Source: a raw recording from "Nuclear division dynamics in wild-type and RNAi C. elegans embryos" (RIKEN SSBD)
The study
3D time-lapse recordings of early C. elegans embryos, either wild type (N2) or with one gene silenced by RNAi, collected to measure nuclear division dynamics.

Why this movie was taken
It is one recording of many, not selected for what it shows, and may be uneventful. The record gives the target as tbx-33 (Y49E10.19); that sequence name is usually assigned to ani-1, so the gene label is uncertain. Label-free DIC, with no fluorescent marker; grey levels are optical contrast. Six panels show six focal planes of the same embryo, 3.5 µm apart, in reading order, so a nucleus can pass from one panel to the next. 180 frames, 40 s apart, 0 to 119.3 min; time since fertilisation is not recorded. Scale 0.158 µm per pixel. Anterior is not marked. No treatment is timed within the movie. Each frame was shrunk and divided by its median brightness, so overall brightness changes over time are not meaningful. 27 frames are missing and black. Events between planes or within 40 s may be missed.

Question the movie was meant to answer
When and where do nuclei divide in this RNAi embryo, and do the divisions differ from wild type?

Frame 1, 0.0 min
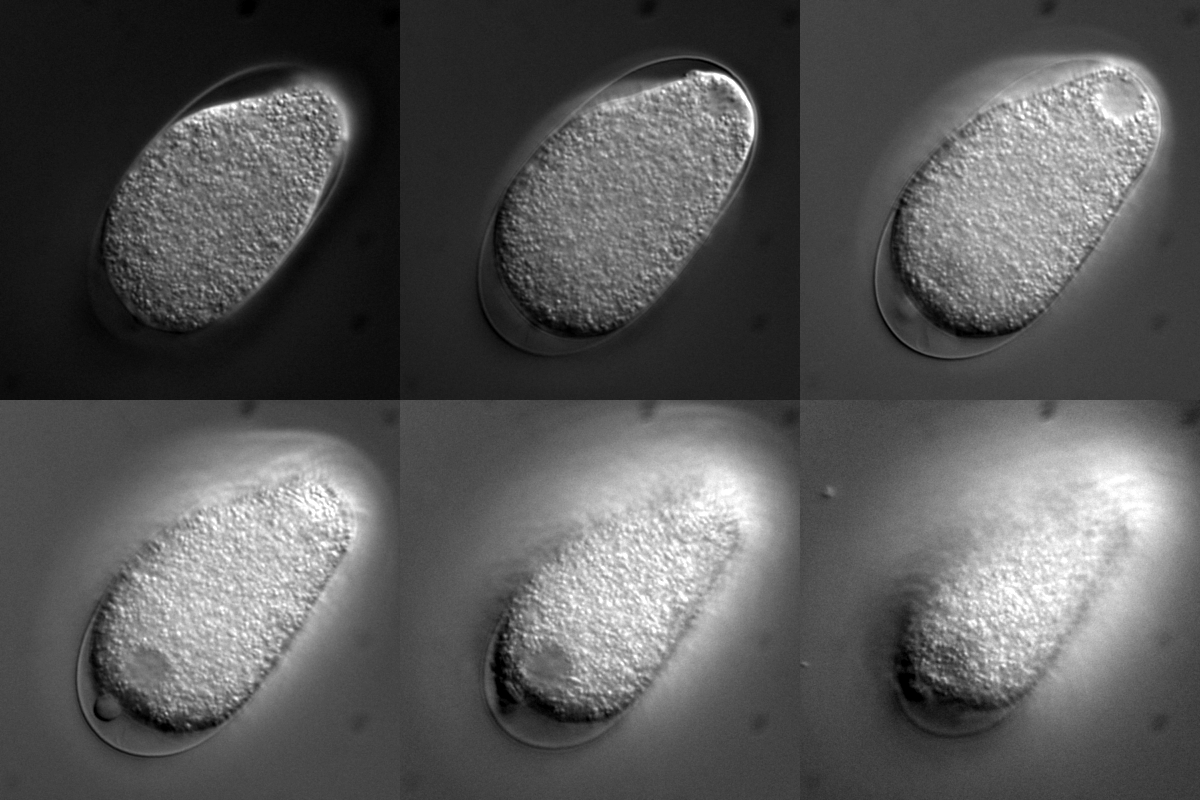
The embryo is a fertilised one-cell *C. elegans* zygote at the pronuclear stage, with its two parental genomes still apart. Its yolk-granule-filled cytoplasm forms one undivided mass inside the eggshell. In DIC the nuclei exclude those granules and appear as smooth discs, one near each end of the cell at different depths. A small round body outside the cell, next to one of these pronuclei, is probably a polar body. That would make this the maternal pronucleus and the anterior end, and the opposite one the sperm-derived pronucleus at the posterior.

In wild type, sperm centrosomes trigger a cortical actomyosin flow that polarises PAR proteins. The pronuclei then meet, centre and rotate with their centrosomes, and an off-centre spindle divides the zygote into a larger AB and a smaller P1. AB then divides before P1.

The recording tests whether silencing one gene alters the timing or position of these divisions. If the target is ani-1, it encodes anillin, which links actin, myosin and septins; other work reports that its loss suppresses cortical ruffling and pseudocleavage. The outline is fairly smooth here, with no deep furrow, but one early frame cannot separate a defect from normal timing.

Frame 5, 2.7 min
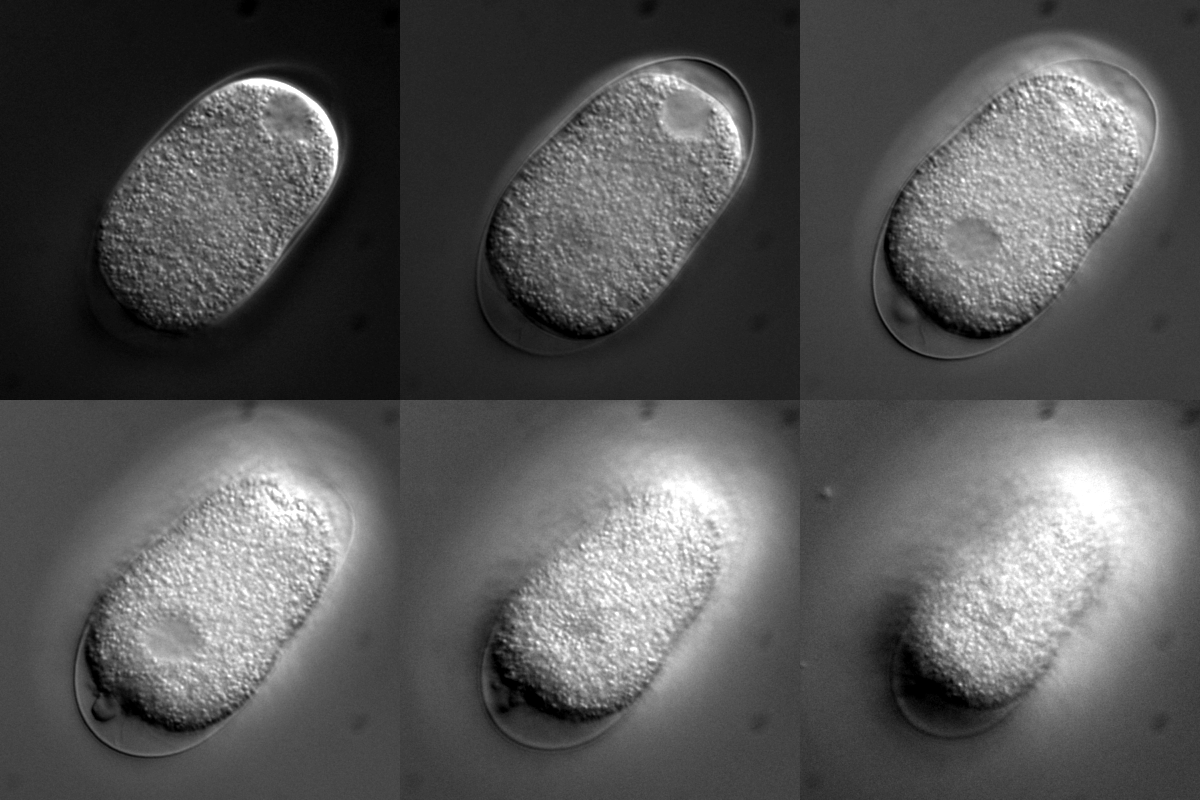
The zygote is still in interphase to early prophase, and its pronuclei have begun approaching each other. The maternal pronucleus has left the cortex beside the polar body and moved inward, while also shifting to the depth planes nearer the other pronucleus. The sperm pronucleus stays close to its own pole but looks larger, consistent with nuclear import as the chromatin decondenses. This asymmetry supports the earlier anterior–posterior assignment. In wild type, cytoplasmic flow and then dynein pulling along sperm-aster microtubules draw the maternal pronucleus posteriorly; neither can be seen directly here.

The cortex is also reshaping the cell. The narrow posterior end has become broad and rounded and has drawn back from the eggshell, while a shallow indentation has appeared along one flank. Actomyosin contraction probably drives both, and the indentation may be a weak pseudocleavage furrow. Reduced anillin could make it shallow, but its depth alone cannot show that. The pronuclei have not met, and no spindle is visible.

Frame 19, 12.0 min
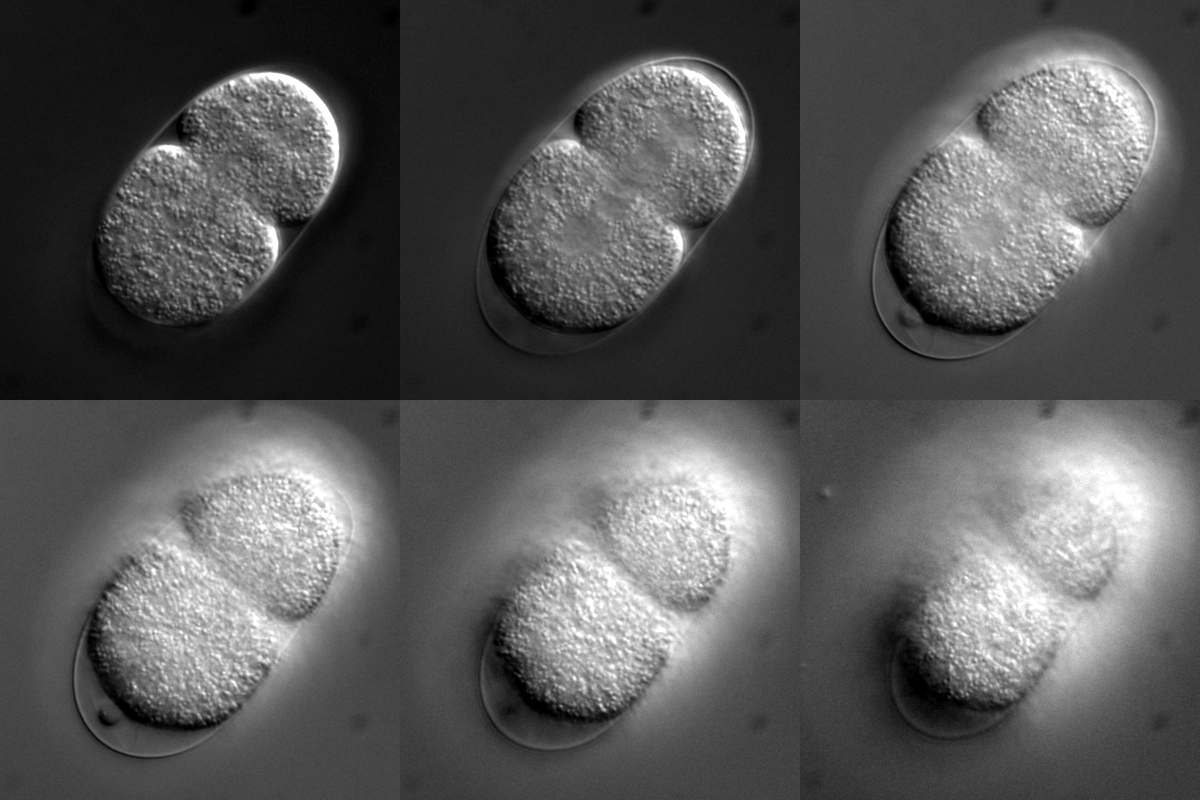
The zygote has completed its first mitosis and is now cleaving off-centre into a larger cell at the polar-body end and a smaller one opposite. This supports the anterior–posterior assignment and identifies the cells as AB and P1. The maternal pronucleus reached mid-cell by 4 min, and by 6 min the two pronuclei were touching near the centre. The smooth nuclear area then shrank and lost its edge, consistent with envelope breakdown, and by 10.7 min an elongated, granule-poor zone along the long axis marked the anaphase spindle.

Cleavage followed quickly, with a deep furrow forming within 80 s, probably through RhoA-driven actomyosin contraction. Granule-poor cytoplasm still spans the neck, and no round daughter nuclei have formed. The earlier flank indentation had relaxed by 4–6 min, as pseudocleavage does.

Alignment and asymmetry look wild-type. The cut is similarly deep on both flanks; anillin loss reportedly makes furrowing more symmetric, but this view cannot exclude asymmetry through the depth.

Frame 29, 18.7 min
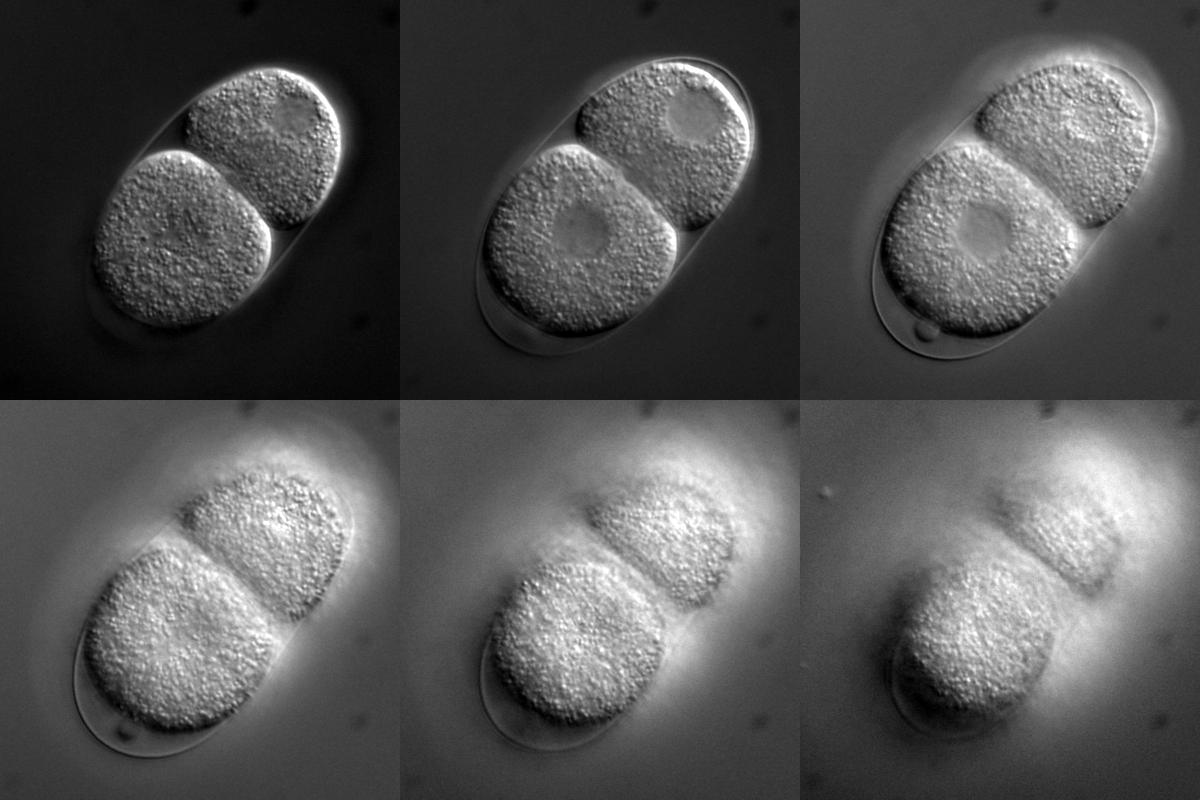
Both daughters have rebuilt single nuclei and are now in interphase of the two-cell stage. By 14.0 min a continuous boundary separated AB from P1 in all six planes and small, smooth nuclei had appeared, AB's beside the new boundary. The cells stay apart afterwards with a flattened contact, so furrowing held, probably followed by sealing and adhesion.

The nuclei then enlarged and their edges sharpened, consistent with import through re-formed envelopes as chromatin decondenses. They also moved apart: AB's nucleus reached mid-cell by about 17 min, while P1's travelled toward the posterior cortex and remains off-centre. Dynein pulling on microtubules from their centrosomes is a likely cause.

Neither cell has a spindle yet, so the wild-type order of AB before P1 is untested. Completed cytokinesis does not rule out *ani-1* silencing, because other work finds early embryonic cleavage can succeed without anillin.

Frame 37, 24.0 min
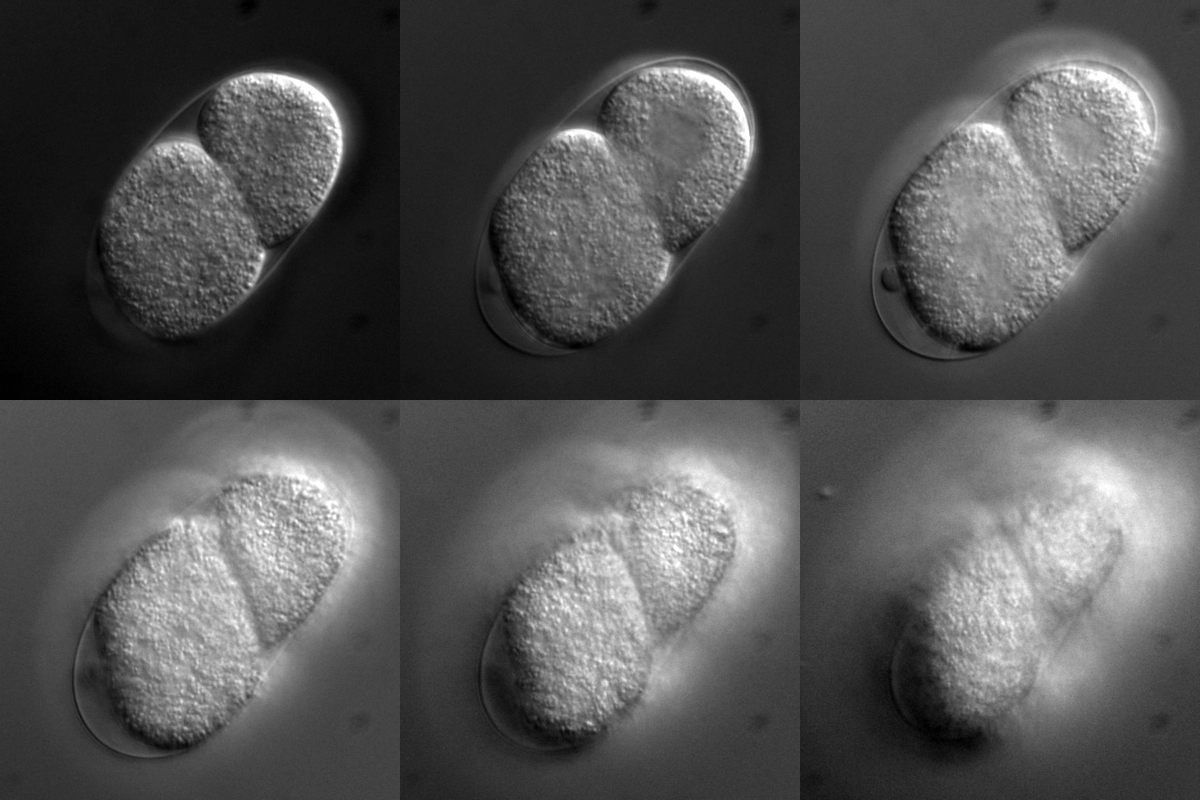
AB has entered mitosis ahead of P1, the wild-type order, and is now probably in anaphase. Its nucleus lost its edge between 22.0 and 23.3 min, consistent with envelope breakdown. P1 still holds a smooth nuclear area at 24.0 min, but its border is softening and it has moved from the posterior cortex toward mid-cell, so P1 is probably in late prophase.

AB then changed shape abruptly. It was round at 23.3 min; 40 s later it was elongated obliquely, with a granule-poor zone along its new long axis. The AB–P1 contact tilted, and the polar body shifted along AB's surface. Spindle elongation inside the confining eggshell probably drives this skew, as in wild type. Faint radial granule patterns above and below AB's nucleus at about 20.7–21.3 min suggest asters stacked through the depth, so the spindle may also have swung toward the focal plane. AB has no cleavage furrow yet.

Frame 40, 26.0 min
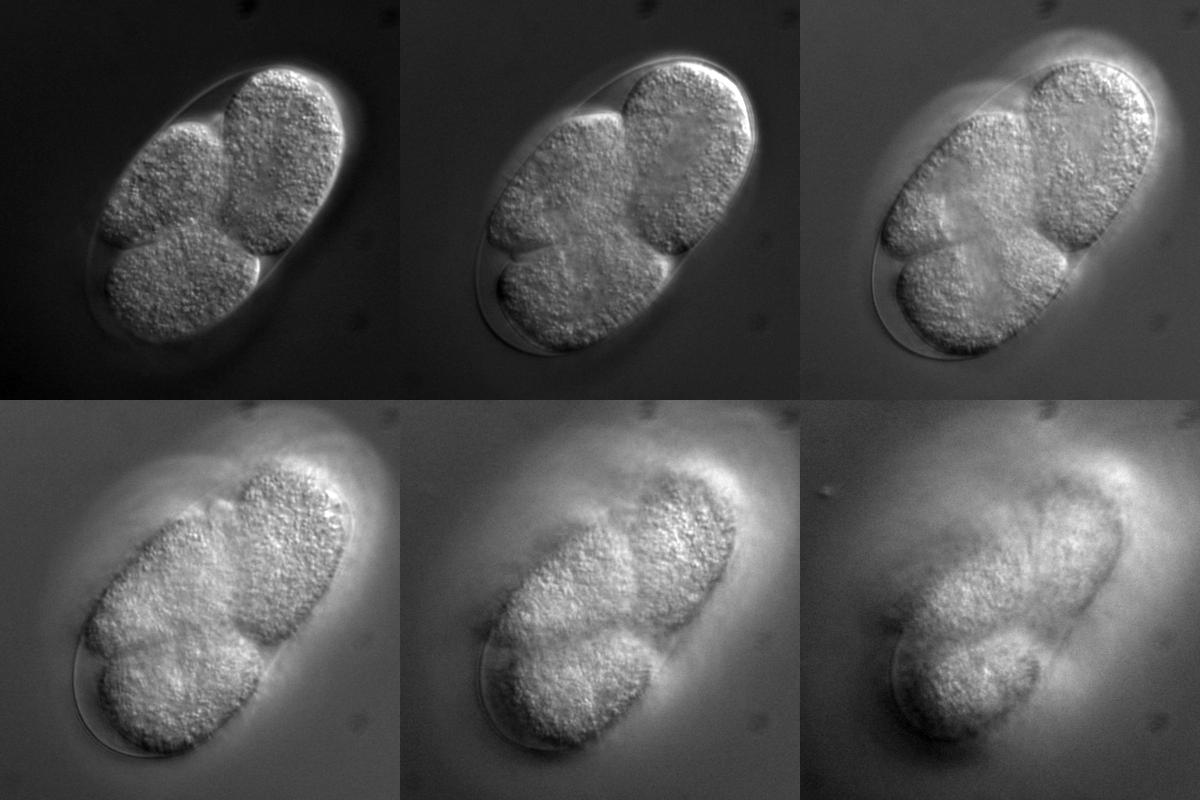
AB is now dividing into two cells, while P1 has followed it into mitosis. By 25.3 min a notch had cut into AB's free flank, and by 26.0 min a boundary separates its daughters in the outermost planes. In the middle planes the furrow still advances from that flank, and granule-poor cytoplasm connects the halves nearer P1. The contractile ring thus appears to close unevenly, with the P1-facing side lagging. Adhesion or resistance at the P1 contact could cause this, so it is not good evidence for normal anillin.

The anterior daughter is probably ABa; the other, pushed posteriorly along P1's flank, is probably ABp, which would mark the dorsal side. A small smooth body in the notch at 25.3 min may be the polar body or a bleb.

P1 has elongated, and its nuclear border has dissolved into a diffuse granule-poor zone along its long axis. This suggests envelope breakdown and spindle assembly roughly 2–3 min after AB, close to the wild-type delay.

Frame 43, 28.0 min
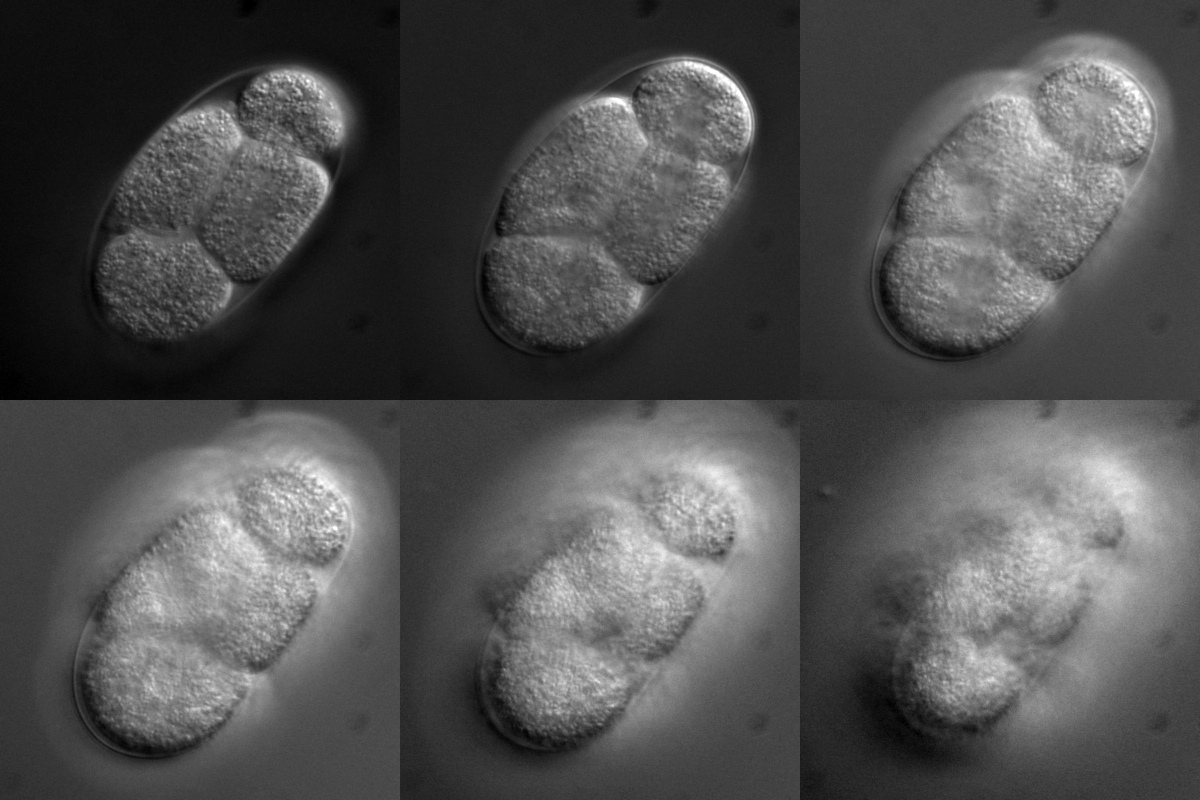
P1 is now cleaving asymmetrically, giving the embryo the wild-type four-cell rhombus. Its outer flank indents at 27.3 min, and by 28.0 min a furrow separates a smaller posterior cell, P2, from a larger EMS. In one middle plane, granule-poor cytoplasm still lies where they meet, probably the spindle midzone, so sealing may be incomplete. P1's furrow trails AB's by about 2 min, close to the wild-type delay. The unequal cut suggests that P1's polarity still displaces its spindle posteriorly.

AB's lagging furrow has also closed: a continuous boundary now separates ABa from ABp, and smooth areas in both suggest nuclei are re-forming. ABa has moved into the gap at the anterior shell, while ABp has broadened along the opposite flank to touch P2. EMS lying opposite ABp supports the dorsal assignment. In wild type, the ABp–P2 contact carries the Notch signal that makes ABp differ from ABa. So far, silencing has not visibly altered division order or geometry.

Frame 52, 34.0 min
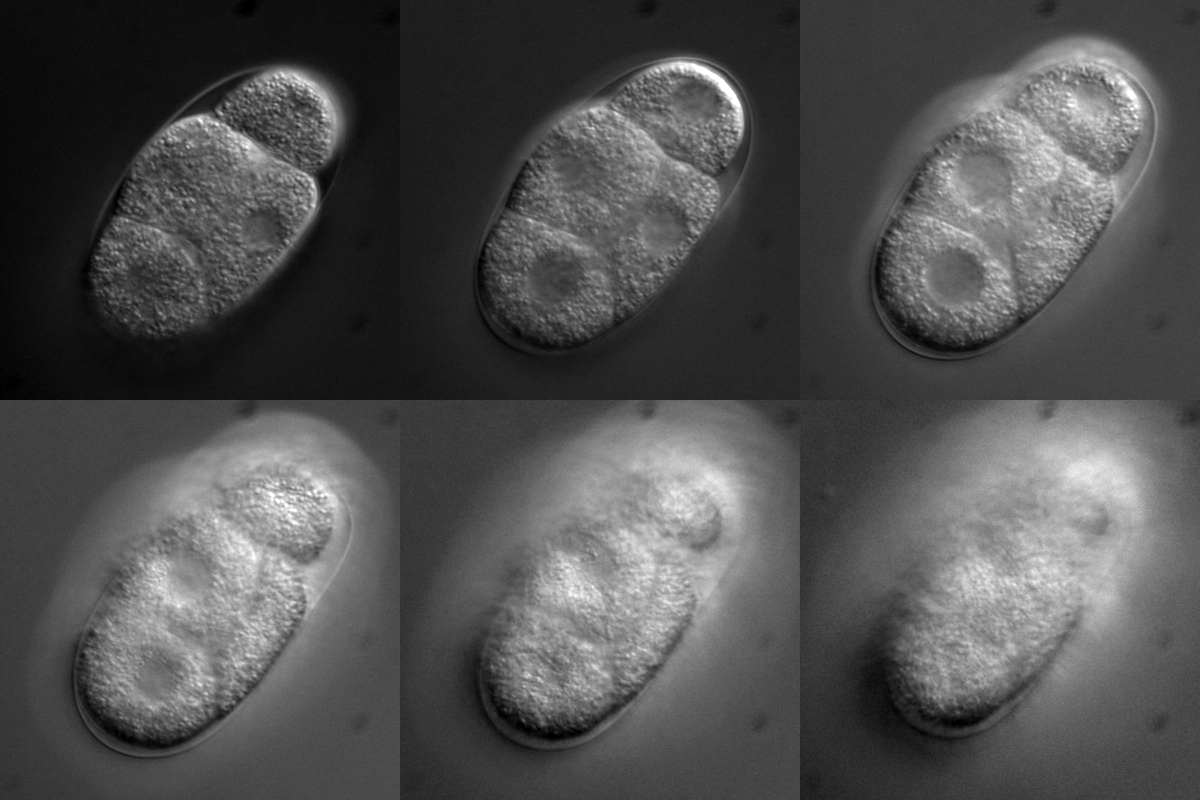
All four cells are now in interphase, probably approaching their next mitoses, with one nucleus each and no visible spindle. P2 and EMS have sealed apart: a boundary without the granule-poor bridge separates them by 29.3 min, so P1's cytokinesis held. ABa's and ABp's nuclei have grown into large, sharply edged discs, consistent with nuclear import and perhaps DNA replication. EMS's nucleus re-formed close to P2, moved inward by 32.0 min, and now lies in the first two planes, probably carried by centrosome-linked microtubules.

The cells have also packed together. EMS has spread anteriorly along ABa's ventral flank, filling the notch between them, while P2 has flattened against its neighbours. Adhesion, probably cadherin-based, and cortical relaxation after cytokinesis could drive this; wild-type EMS also extends anteriorly. In wild type, the broad P2–EMS contact carries the Wnt signal that specifies EMS's endoderm lineage. No division defect is visible; the order and timing of the next round will be the next test.

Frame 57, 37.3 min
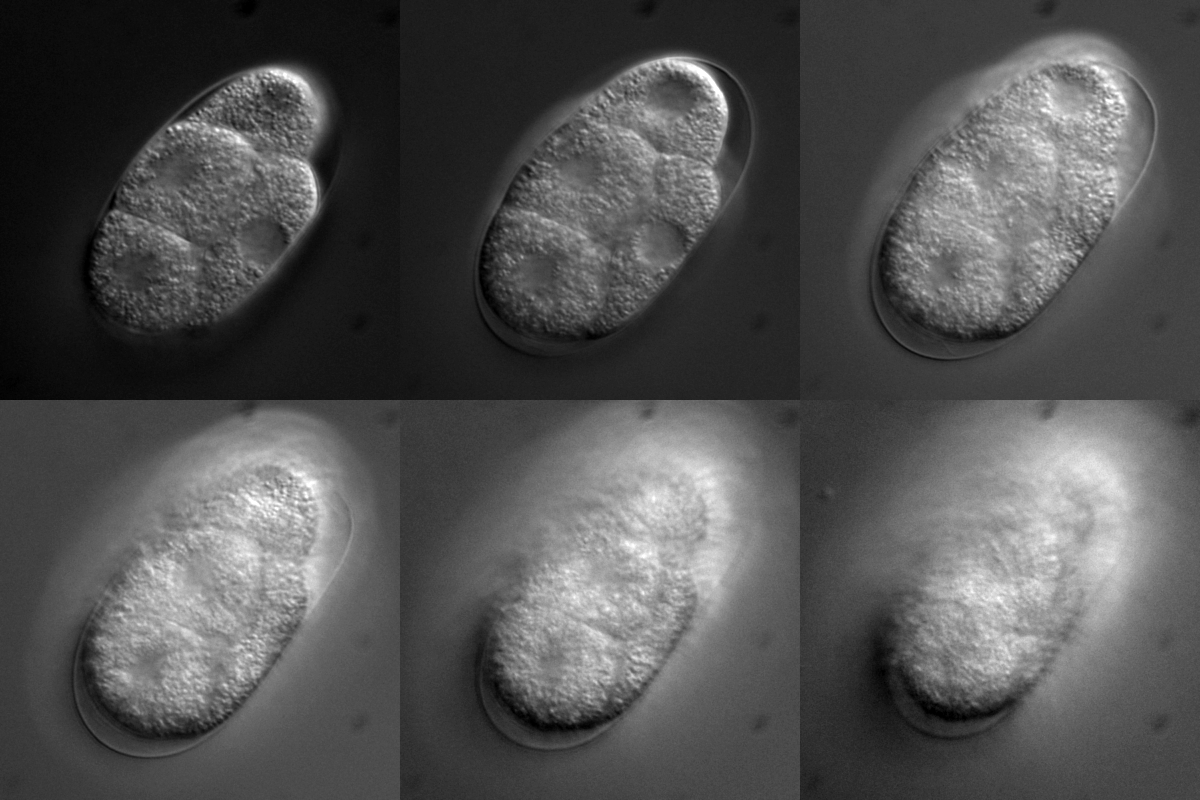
ABa and ABp have entered mitosis together while EMS and P2 remain in interphase or early prophase, so the wild-type order holds into the third round. Both AB daughters still have sharp-edged nuclei at 34.7 min. ABp's border then softens by about 35.3–36.0 min and ABa's by 36.7 min, leaving diffuse granule-poor zones, consistent with envelope breakdown. This is roughly 13–14 min after AB's own breakdown. EMS's nucleus stays crisp, and P2's smooth nuclear area persists.

By 37.3 min, ABa has granule-poor areas in both shallow and deep planes, with a less distinct middle. Its spindle or asters may therefore be stacked through the depth, roughly along the left–right axis, as in wild type; ABp is less clear. Neither cell has a visible furrow yet.

The embryo has also drawn back from the anterior shell, and P2 from part of the posterior shell. Mitotic rounding or spindle-driven thickening through the depth could shorten it in this plane.

